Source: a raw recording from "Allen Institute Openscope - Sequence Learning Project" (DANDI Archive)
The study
Head-fixed mice on a running wheel passively watch three 2 s natural movie clips (A, B, C) while two-photon microscopy images four visual cortical areas at two depths each. It asks whether cortical neurons come to predict a learned sequence, and whether this is common to several areas.

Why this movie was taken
It is one of many recordings, an excerpt of a training session (one earlier on record) about 32 min in, repeats 317-327 of 500 of A-B-C; it was not chosen for its content. Awake female mouse 703102, 136 days old, Cux2-CreERT2;Camk2a-tTA;Ai93 (GCaMP6f in upper-layer excitatory neurons, brighter when a cell fires). Lateromedial area (LM), 169 µm deep. Left: fluorescence, fixed contrast. Right: dF/F against each pixel's median in this clip, 0% black to +52% white; flickering speckle is noise. 142 frames, 0-59.32 s, about 0.42 s apart, each averaging 4 raw frames, smoothed; 1.21 µm per pixel. Motion-corrected by the authors; bleaching uncorrected. Clips run back to back: A starts at -1.2 s and every 6 s after (4.8, 10.8 ... 58.8), B from 0.8 s, C from 2.8 s. Running averages 0-3 cm/s until 45 s, then 7, 10, 7, 5, 20 cm/s per 3 s.

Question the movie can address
Which cells change brightness, when, and does this bear any relation to the clips or to running?

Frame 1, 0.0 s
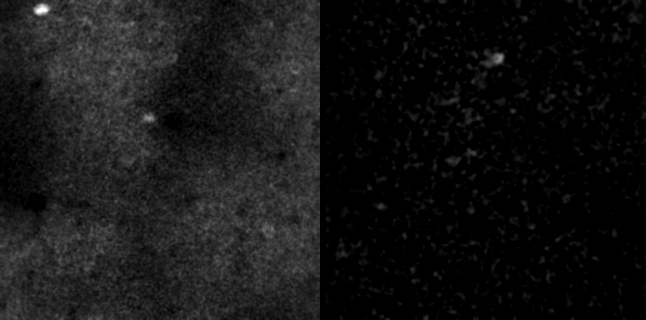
This is upper layer 2/3 of LM, a higher visual area that receives input from V1 and thalamus and, through feedback, from other cortical areas. Its excitatory pyramidal cells carry GCaMP6f: spikes open voltage-gated calcium channels, calcium binds the sensor, and fluorescence rises within tens to hundreds of milliseconds and decays over several hundred, so single spikes blur together here. Labelled somata appear as faint rings because the sensor is largely excluded from the nucleus, and they sit in a haze of labelled dendrites and axons. Blood vessels carry no sensor and absorb light, which probably explains the dark patches. After hundreds of A-B-C repeats, the question is whether cells fire at fixed points in the sequence, follow running, or do neither.

Now, about 1.2 s into clip A with the mouse nearly still, the population is mostly quiet, as is typical of sparse layer 2/3 firing. One soma-sized patch in the upper middle of the field stands clearly above its median, probably a cell that has recently fired, and a weaker patch lies near a faint ring-shaped soma closer to the centre. The two brightest bodies show no comparable rise; they may hold high resting calcium or much sensor, or be unhealthy. One frame cannot tie any of this to clip A.

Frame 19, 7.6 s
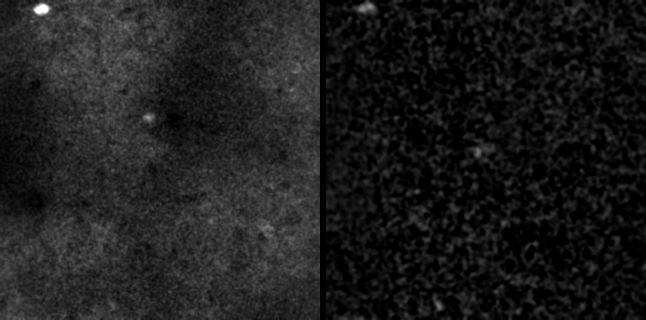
Layer 2/3 fires as brief events in changing cells rather than as one synchronous wave. The upper-middle cell has dropped back by 1.3 s, when a soma in the lower right is active early in clip B. Late in B several others are up, a top-edge cell most clearly, and as C begins (2.9 s) a triangular soma in the lower right of centre rises together with the central bright body. About 1 s into C a small upper-left soma exceeds the +52% ceiling, its cytoplasmic ring bright around a darker nucleus. That cell probably fired a burst; its signal is gone by 5.0 s, a fall that fits GCaMP6f unbinding as calcium is pumped out.

The next A brings in another set (5.5 s): a round soma below and right of centre, an upper-left one to the left of the C cell, and one at the right edge. Then the brightest body in the field, near its upper-left corner, itself exceeds the ceiling as A gives way to B (6.7-7.2 s), with a faint process lit nearby, and is falling by 7.6 s. It is therefore an active neuron despite its high resting signal. The lower-right cell shows no comparable rise 0.8 s into this B, so it does not respond on every pass. The mouse barely moves, so running cannot easily explain these events.

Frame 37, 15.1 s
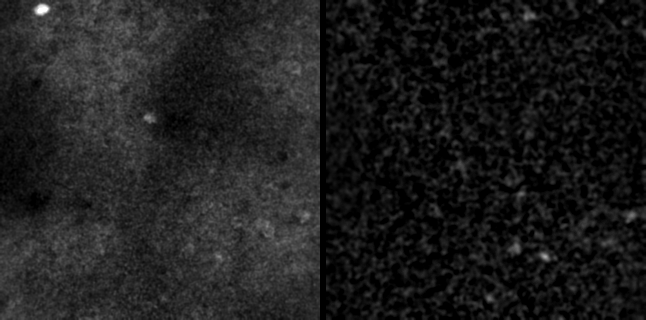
Cells keep firing in turn, and several now return at the clip point where they fired one pass earlier. The triangular soma, probably a pyramidal cell body, rises strongly as B gives way to C (8.8 s), as it did at 2.9 s, and is modestly up again 0.3 s into the next C (15.1 s). The small upper-left soma peaks 1.3 s into C (10.1 s), again in mid-C, and the top-edge cell fires late in B (8.4, 14.3 s). The strongest event comes 1.0 s into A (11.8 s), when the soma below and right of centre, about 60 µm from the triangular one, the more lateral upper-left soma and a right-edge cell are at or beyond the ceiling together; all three were up at this point of the previous A.

Two or three passes make clip-linked input plausible but cannot separate a late-B response from one to C, or from anticipation of it. Other cells argue against one shared rhythm. The lower-right soma exceeds the ceiling early in B (13.0-13.5 s) after skipping the previous B, and the right-edge cell bursts again late in B (14.7 s), so it is not confined to A. The mouse remains nearly still, making running an unlikely driver. The central bright body rises with the triangular soma once more at 8.8 s, and the field stays aligned to within half a micrometre, so it is probably active rather than displaced.

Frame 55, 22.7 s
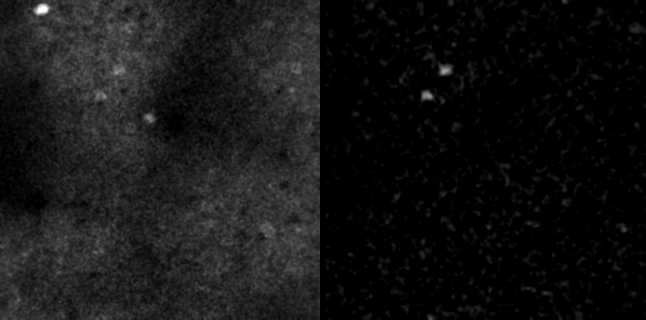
A few cells keep firing at fixed points in the sequence, while the mouse stays nearly still. The small upper-left soma exceeds the ceiling 1.2 s into C (16.0 s) and again 1.1-1.5 s into the next C (21.9-22.3 s), fading by 22.7 s, so it has now been active in every C so far. The triangular soma is up 0.2 s into C (21.0 s), the top-edge cell late in B (20.2 s), and the soma below and right of centre with the lateral upper-left one 0.9 s into A (17.7 s), their third A pass running, though more weakly. Such timing suggests that their inputs carry particular clip moments, although a learned expectation of those moments would look the same while the order is fixed.

Other responses come and go. An upper-right corner cell fires as C gives way to A (16.8 s) and is weakly up late in the next C. A large soma below centre fires strongly at 16.4 s but not at 22.7 s, while another upper-left cell is active at 22.7 s only, and almost none fire as B begins (18.9 s), when the lower-right soma again skips its turn. So reliable and unreliable cells lie side by side, consistent with the trial-to-trial variability known for visual cortex.

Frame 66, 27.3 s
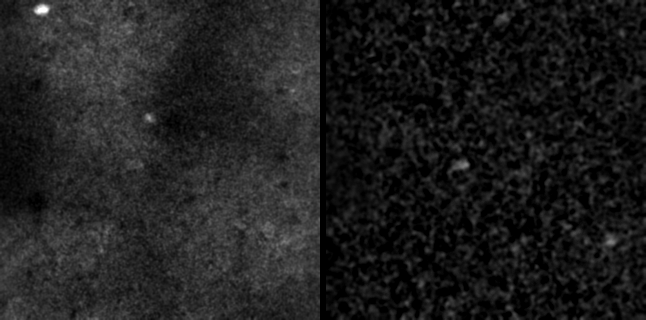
Small groups of cells still take turns firing, and early B now gives one of the strongest events. The ring-shaped lower-right soma exceeds +52% at 0.4 s into B (25.2 s), with a faint line beside it that may be a dendrite. It falls to a weak signal 0.4 s later and is gone by 26.5 s, which suggests a short burst. This is the same soma that fired early in B near 1.3 s and at 13.0 s, so it has responded on three of five B passes.

The soma below and right of centre fires strongly 0.8 s into A (23.6 s), its fourth A pass in a row, with the lateral upper-left soma weakly up. Right-edge cells are up too, as at 11.8 s but only weakly on the intervening pass, and one is weakly up again late in B. The triangular soma, a separate cell, rises 0.1 s into C (26.9 s), keeping its B-to-C timing. The small upper-left soma is silent by 23.6 s. The mouse is still nearly motionless, so these changes need no running signal. The field-wide haze varies too, but by the same amount over vessels as over tissue and in step with the clips, so it is probably screen light reaching the detector rather than neuropil activity.

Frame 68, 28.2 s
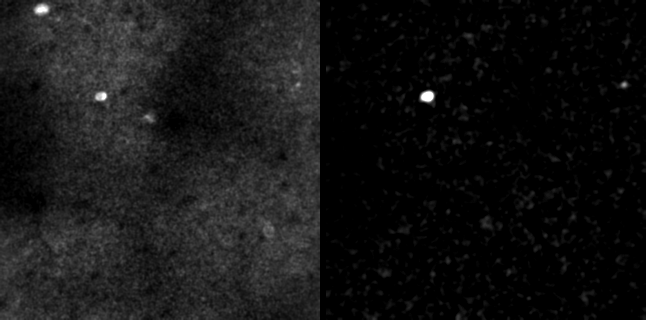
A single layer 2/3 neuron fires strongly in mid-C while most of its visible neighbours stay quiet. The small upper-left soma goes from no detectable signal 0.5 s into C to beyond +52% at 1.0 s, and is still there at 1.4 s. This suggests a burst with continued spiking or slow calcium clearance, which the ceiling cannot separate. Its rise comes as the surrounding haze dims, and that haze tracks the clips like stray screen light, so background is an unlikely cause. A faint streak below it at 27.8 s may be a calcium-filled dendrite.

This soma has now been active at nearly the same point in all five C passes, which makes chance a poor explanation and a C-linked input likely. An upper-middle soma, also weakly up about 1 s into earlier C passes, rises only at 1.0 s. A small spot near the right edge is weakly up at 1.4 s, well away from the early-A cells. The weak central and lower-right signals at 27.3 s, seen near this point of C before, vanish within one sample. The mouse is nearly still, so running is an unlikely driver.

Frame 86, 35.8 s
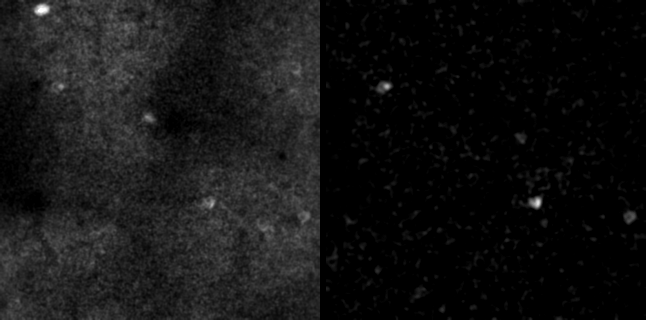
Three layer 2/3 cells fire again at their own points in the sequence, which makes clip-linked input hard to avoid. The lower-right soma exceeds the ceiling 0.3-0.8 s into B (31.1-31.6 s), the fourth of six B passes on which it has fired, and is nearly cleared by 1.2 s. The small upper-left soma, silent by 0.6 s into A (29.4 s), is strongly up again 1.3 s into the next C (34.1 s) and fading by 34.5 s, its sixth C in a row. The soma below and right of centre is weakly up 1.1 s into A (29.9 s) and strongly up 1.0 s into the next A (35.8 s). So its response varies in size from pass to pass while its timing holds.

The triangular soma is up as B gives way to C (32.8 s), confirming that it and the early-A soma are separate cells with separate timing. At 35.8 s the lateral upper-left soma and a right-edge cell join the early-A soma, as they have on earlier A passes, though the edge cell also fires at 32.8 s. The mouse remains nearly still, so running probably does not drive these responses.

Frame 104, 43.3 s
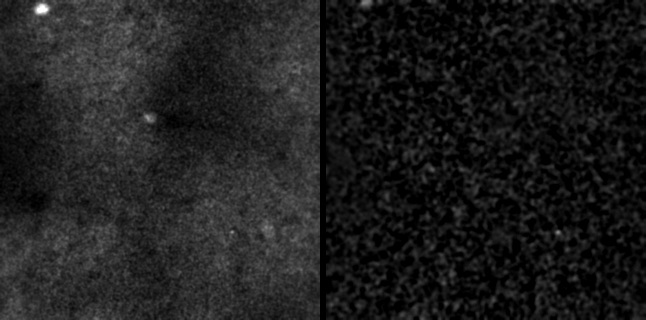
The sequence again calls up the same cells in the same order, strong evidence that part of this population carries clip-linked input. The lower-right soma fires strongly 0.2-0.6 s into B (37.0-37.4 s), the small upper-left soma exceeds the ceiling 1.2 s into C (40.0 s), and the soma below and right of centre does so 0.9 s into A (41.7 s) and is still up at 42.1 s, its seventh A pass running. A right-edge cell joins it beyond +52%, with a second edge cell weakly up and the lateral upper-left soma active at 41.7 s but fading by 42.1 s. The upper-right corner cell fires strongly at the C-to-A boundary (40.8 s), as at 16.8 s, so its input could reflect late C or anticipation of A. The large soma below centre fires late in C (40.4 s), as at 16.4 s, but both skipped the C passes between or were near baseline there.

Reliability is partial. The lower-right soma shows no response 0.5 s into the next B (43.3 s), the third B it has skipped. By then nearly all somata are quiet as their calcium clears. The mouse is still nearly motionless, making running an unlikely driver.

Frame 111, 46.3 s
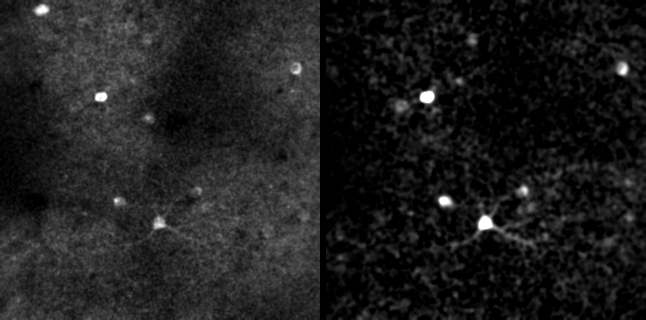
Cells fire at their usual clip C points just as the mouse starts running (about 7 cm/s from 45 s), and clearly more of them than on any earlier C pass. The triangular soma and the central bright body rise together 0.2 s into C (45.0 s). The small upper-left soma is weakly up at 0.6 s, then beyond +52% at 1.1 and 1.5 s, its eighth C in a row, now with thin calcium-filled dendrites beneath it. An upper-middle soma flashes at 1.1 s and is nearly gone by 1.5 s. These timings match those seen with the mouse nearly still, so running is not required. In V1 activity rises on average with running speed, while the sign varies among higher visual areas (PMC8967903); here running, or the arousal that comes with it, may be enlarging and widening the response.

At 1.5 s into C a pyramidal soma below centre also lights up, its branching dendrites probably loaded by a burst. It is the large cell active late in C at 16.4 and 40.4 s, so its response recurs, but unreliably. Its neighbours and an upper-right ring-shaped soma rise too, and here clip and running cannot be separated. Late in B, before the run, the top-edge cell and then a right-edge one had fired.

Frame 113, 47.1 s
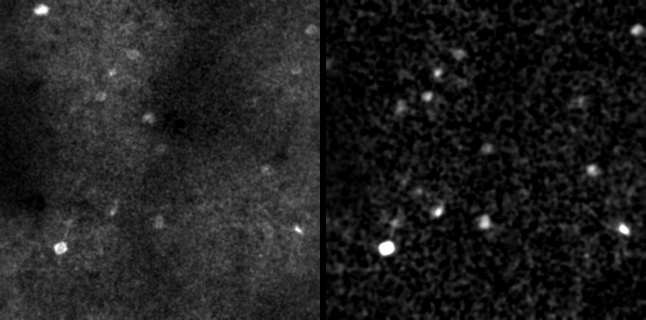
One group of layer 2/3 cells hands over to another as C gives way to A. The upper-right corner cell, silent 1.5 s into C, exceeds the ceiling at 1.9 s and fades by 0.3 s into A. It was also active around this boundary at 16.8 and 40.8 s, with the mouse nearly still, so a late-C input or anticipation of A explains it better than locomotion, although it skips many passes.

The pyramidal cell below centre clears its calcium unevenly. Within one sample (0.42 s) its dendritic signal falls to about an eighth of its peak while the soma keeps about four fifths, and the soma weakens only later. Thin dendrites usually extrude calcium faster because of their high surface-to-volume ratio, which would explain the difference.

Early in A, a lower-left soma fires strongly, joined by a small right-edge cell and several weaker ones. The right-edge cell fired just after A onset on most earlier passes, so A drives it rather than running. The lower-left soma was weakly up 0.4 s into A at 17.2 and 41.2 s, with the mouse nearly still. Its strong response now therefore looks more like an A-linked response that is larger during running than like a new recruit, though one pass cannot prove this.

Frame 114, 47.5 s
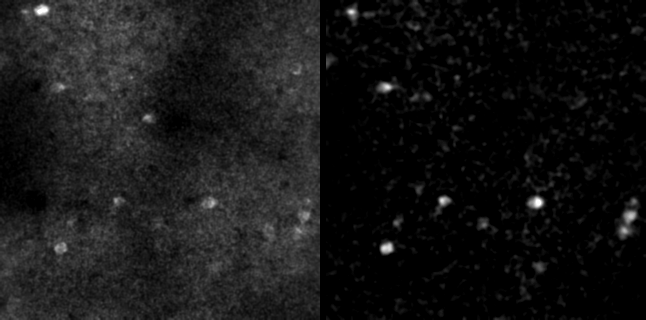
The familiar early-A group fires again, now while the mouse runs. The soma below and right of centre, undetectable 0.3 s into A, nears the ceiling by 0.7 s. This is its eighth A pass in a row and the first during locomotion, so clip-linked input, or learned anticipation, explains it and running does not. Right-edge cells are up with it, and the lateral upper-left soma joins, as on most earlier A passes.

The late-C cells are finishing: the upper-right corner cell is silent and the pyramidal cell below centre is only faint. The lower-left soma falls back under the ceiling as its calcium clears.

Left of centre, a soma is up again beside a short bright segment, perhaps its own dendrite. It is the neighbour that lit up with the pyramidal cell late in C and was not clearly active on earlier passes, so running or the accompanying arousal may have recruited it. The resting rings keep their place and contrast, so a focus shift is not needed to explain it.

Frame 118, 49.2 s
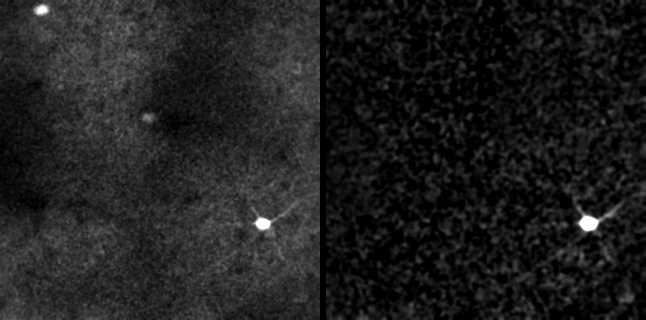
A single neuron now bursts hard out of an almost silent population. The early-A cells finish first: the lower-left and left-of-centre somata are gone by 1.2 s into A, while the soma below and right of centre, the lateral upper-left cell and one right-edge cell are still up then and gone by 1.6 s, as spiking stops and calcium clears. Nearly every soma is quiet as B begins, although the mouse is running at about 10 cm/s, so locomotion alone does not keep these cells active.

By 0.4 s into B, the lower-right soma goes from undetectable to far above the ceiling within one sample, with several dendrites lit. Spikes back-propagating into the dendrites, opening calcium channels there, probably explain this. The steady resting tissue argues against a focus shift. This is the same soma that fired early in B at 1.3, 13.0, 25.2, 31.1 and 37.0 s, so it has now responded on six of nine B passes, five of them with the mouse nearly still. Early-B input therefore drives it, though not every time.

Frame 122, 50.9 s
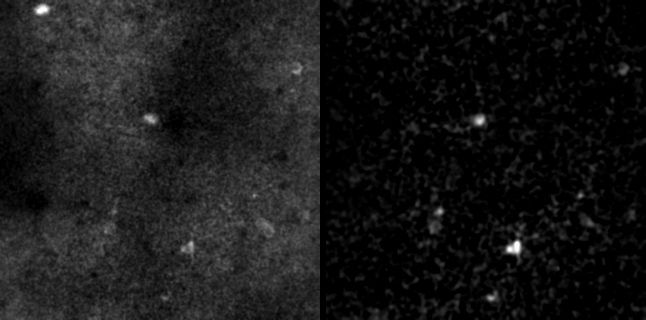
The lower-right neuron stops its burst and clears its calcium over about 1.3 s, while the population turns over from B to C. Its dendrites are nearly undetectable by 0.8 s into B, but its soma stays beyond +52%, shrinks by 1.3 s and is only weakly up by 1.7 s. This again suits faster extrusion in thin processes.

Meanwhile a right-side ring-shaped soma builds up through B and fades as C starts. The top-edge cell is up 1.3 and 1.7 s into B, as it has been late in all eight earlier B passes, so its input is clip-linked whether the mouse is still or running.

At 0.1 s into C the triangular soma exceeds the ceiling and the central bright body rises with it, the same pairing seen at 2.9, 8.8 and 45.0 s. The triangular soma has now fired at every B-to-C transition, nine in a row, which could be a late-B response or one to the start of C. Running (about 10 cm/s) is not needed, since most of these came with the mouse nearly still.

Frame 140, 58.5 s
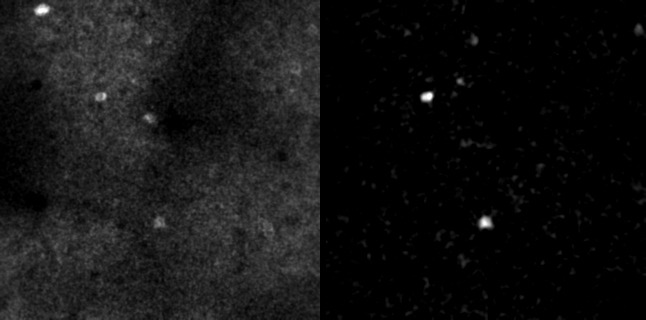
The sequence replays a recognisable set of cells, so some LM neurons clearly carry clip-linked input. The small upper-left soma exceeds the ceiling in mid-C on both passes (52.2 and 58.1 s) and is silent at the moments sampled between, making ten C passes out of ten. The soma below and right of centre returns 0.6-1.1 s into A (53.4-53.9 s) with the lateral upper-left one; a lower-left soma is up at 0.6 s, but it is a neighbour of the one that burst at 47.1 s, which stays silent. The lower-right soma bursts beyond the ceiling again early in B (55.1-55.5 s), after a rarer response near A onset (53.0 s). At 0.4 s into C (57.2 s) the triangular soma, central bright body and a bottom cell are up together, and a ring-shaped soma joins them strongly, as at this point of the previous C. By 1.7 s the pyramidal cell below centre is up and the upper-right corner cell is weakly so, as late in some earlier C passes.

Late A is nearly silent although the mouse runs (about 5-7 cm/s), and a speed-up to 20 cm/s near 57 s adds only a few cells. Running may change gain but does not set this order. Whether these cells predict C or merely respond to its images, this movie cannot say, because the order never changes.

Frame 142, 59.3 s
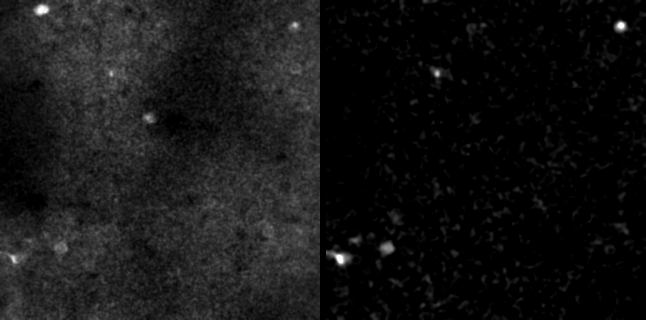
LM layer 2/3 hands over from its late-C cells to an early-A group once more as the recording ends, with the mouse running at about 20 cm/s. The small upper-left soma and the pyramidal cell below centre lose their signals within one sample, by 0.1 s into A. Calcium clearance after spiking stops explains this; the pyramidal cell faded more slowly at 47 s, but its burst was then far larger.

By 0.5 s into A, a soma at the lower-left edge, with a short process, exceeds the ceiling. It is not the cell that burst at 47.1 s, and its only other clear response came in C at 45.9 s, so it has no established clip timing. Its weaker neighbour is the 47.1 s cell, up again early in A after missing the previous A, so it responds to some A passes only. A small upper-left spot that was also up early in A at 47.1 s joins them, as does an upper-right soma separate from the late-C corner cell. The soma below and right of centre is still silent, but on earlier passes it usually appeared about 0.6-1.0 s into A, so the movie ends too soon to call this a miss.

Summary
Layer 2/3 excitatory cells in LM combine input from V1, thalamus and other cortical areas. When they spike, calcium enters and GCaMP6f brightens, then dims as calcium is cleared. Throughout this minute, small groups fired in turn against a mostly quiet population.

With the mouse nearly still, a repeating order was present from the first passes. A round soma below and right of centre fired early in A (5.5, 11.8, 23.6, 41.7 s), a lower-right soma early in some B passes (1.3, 13.0, 25.2, 31.1, 37.0 s), a top-edge cell late in B, a triangular soma as B gave way to C, and a small upper-left soma in mid-C (3.8, 16.0, 21.9, 27.8, 40.0 s). An upper-right corner cell and a pyramidal cell below centre joined late in some C passes.

After running began at 45 s the same cells kept these timings, and more cells joined, most of all at 45-48 s. The lower-right neuron burst early in B (49.2, 55.1 s), and the recording ended with an early-A group (59.3 s).

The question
Largely answered for these cells. The upper-left soma, the triangular soma and the top-edge cell responded on ten of ten passes and the early-A soma on all nine complete A passes, each at a fixed position in the field; sizes varied while timing held, as reported for movie responses in V1 (PMC8397750). Others skip passes, such as the lower-right soma (seven of ten), or show no clear pattern.

Running is neither required nor sufficient: most repeats came with the mouse nearly still, and the field was nearly silent as B began at 10 cm/s. Yet about two to two and a half times as many cells were active per sample after 45 s. There is one running bout, so arousal or chance could contribute.

The fixed order here cannot separate image responses from prediction. In another recording of this field five days later, with clips and grey screens in random order, the matching upper-left soma responded to all six C clips whatever came before, and the triangular soma at the end of all seven B clips whatever followed. That favours responses to C and to late B over prediction of the next clip, for these two cells.

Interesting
1. In the pyramidal cell (46.3-46.7 s) dendritic signal fell to about an eighth in one sample while the soma kept about four fifths; the lower-right neuron did much the same at 49.2-49.6 s. Thin processes may extrude calcium faster. Confident of the observation, less of the cause. Faster imaging with fitted decays would test it.

2. The central bright body rose with or just after the triangular soma at seven of ten B-to-C transitions (for example 2.9, 8.8, 45.0, 50.9 s), and the brightest body of all fired at 6.7-7.2 and 13.0 s. Both are therefore probably functioning cells despite high resting signal; movement is unlikely, since the field stayed aligned within half a micrometre. Shared input is a better guess than connection. Paired recording would test it.

3. The field-wide haze repeats with the clips, but it changes by the same amount over vessels as over tissue and has the same time course in another mouse and area. It is probably screen light reaching the detector, so it should not be read as neuropil activity. Fairly confident. Recording with the laser off would test it.

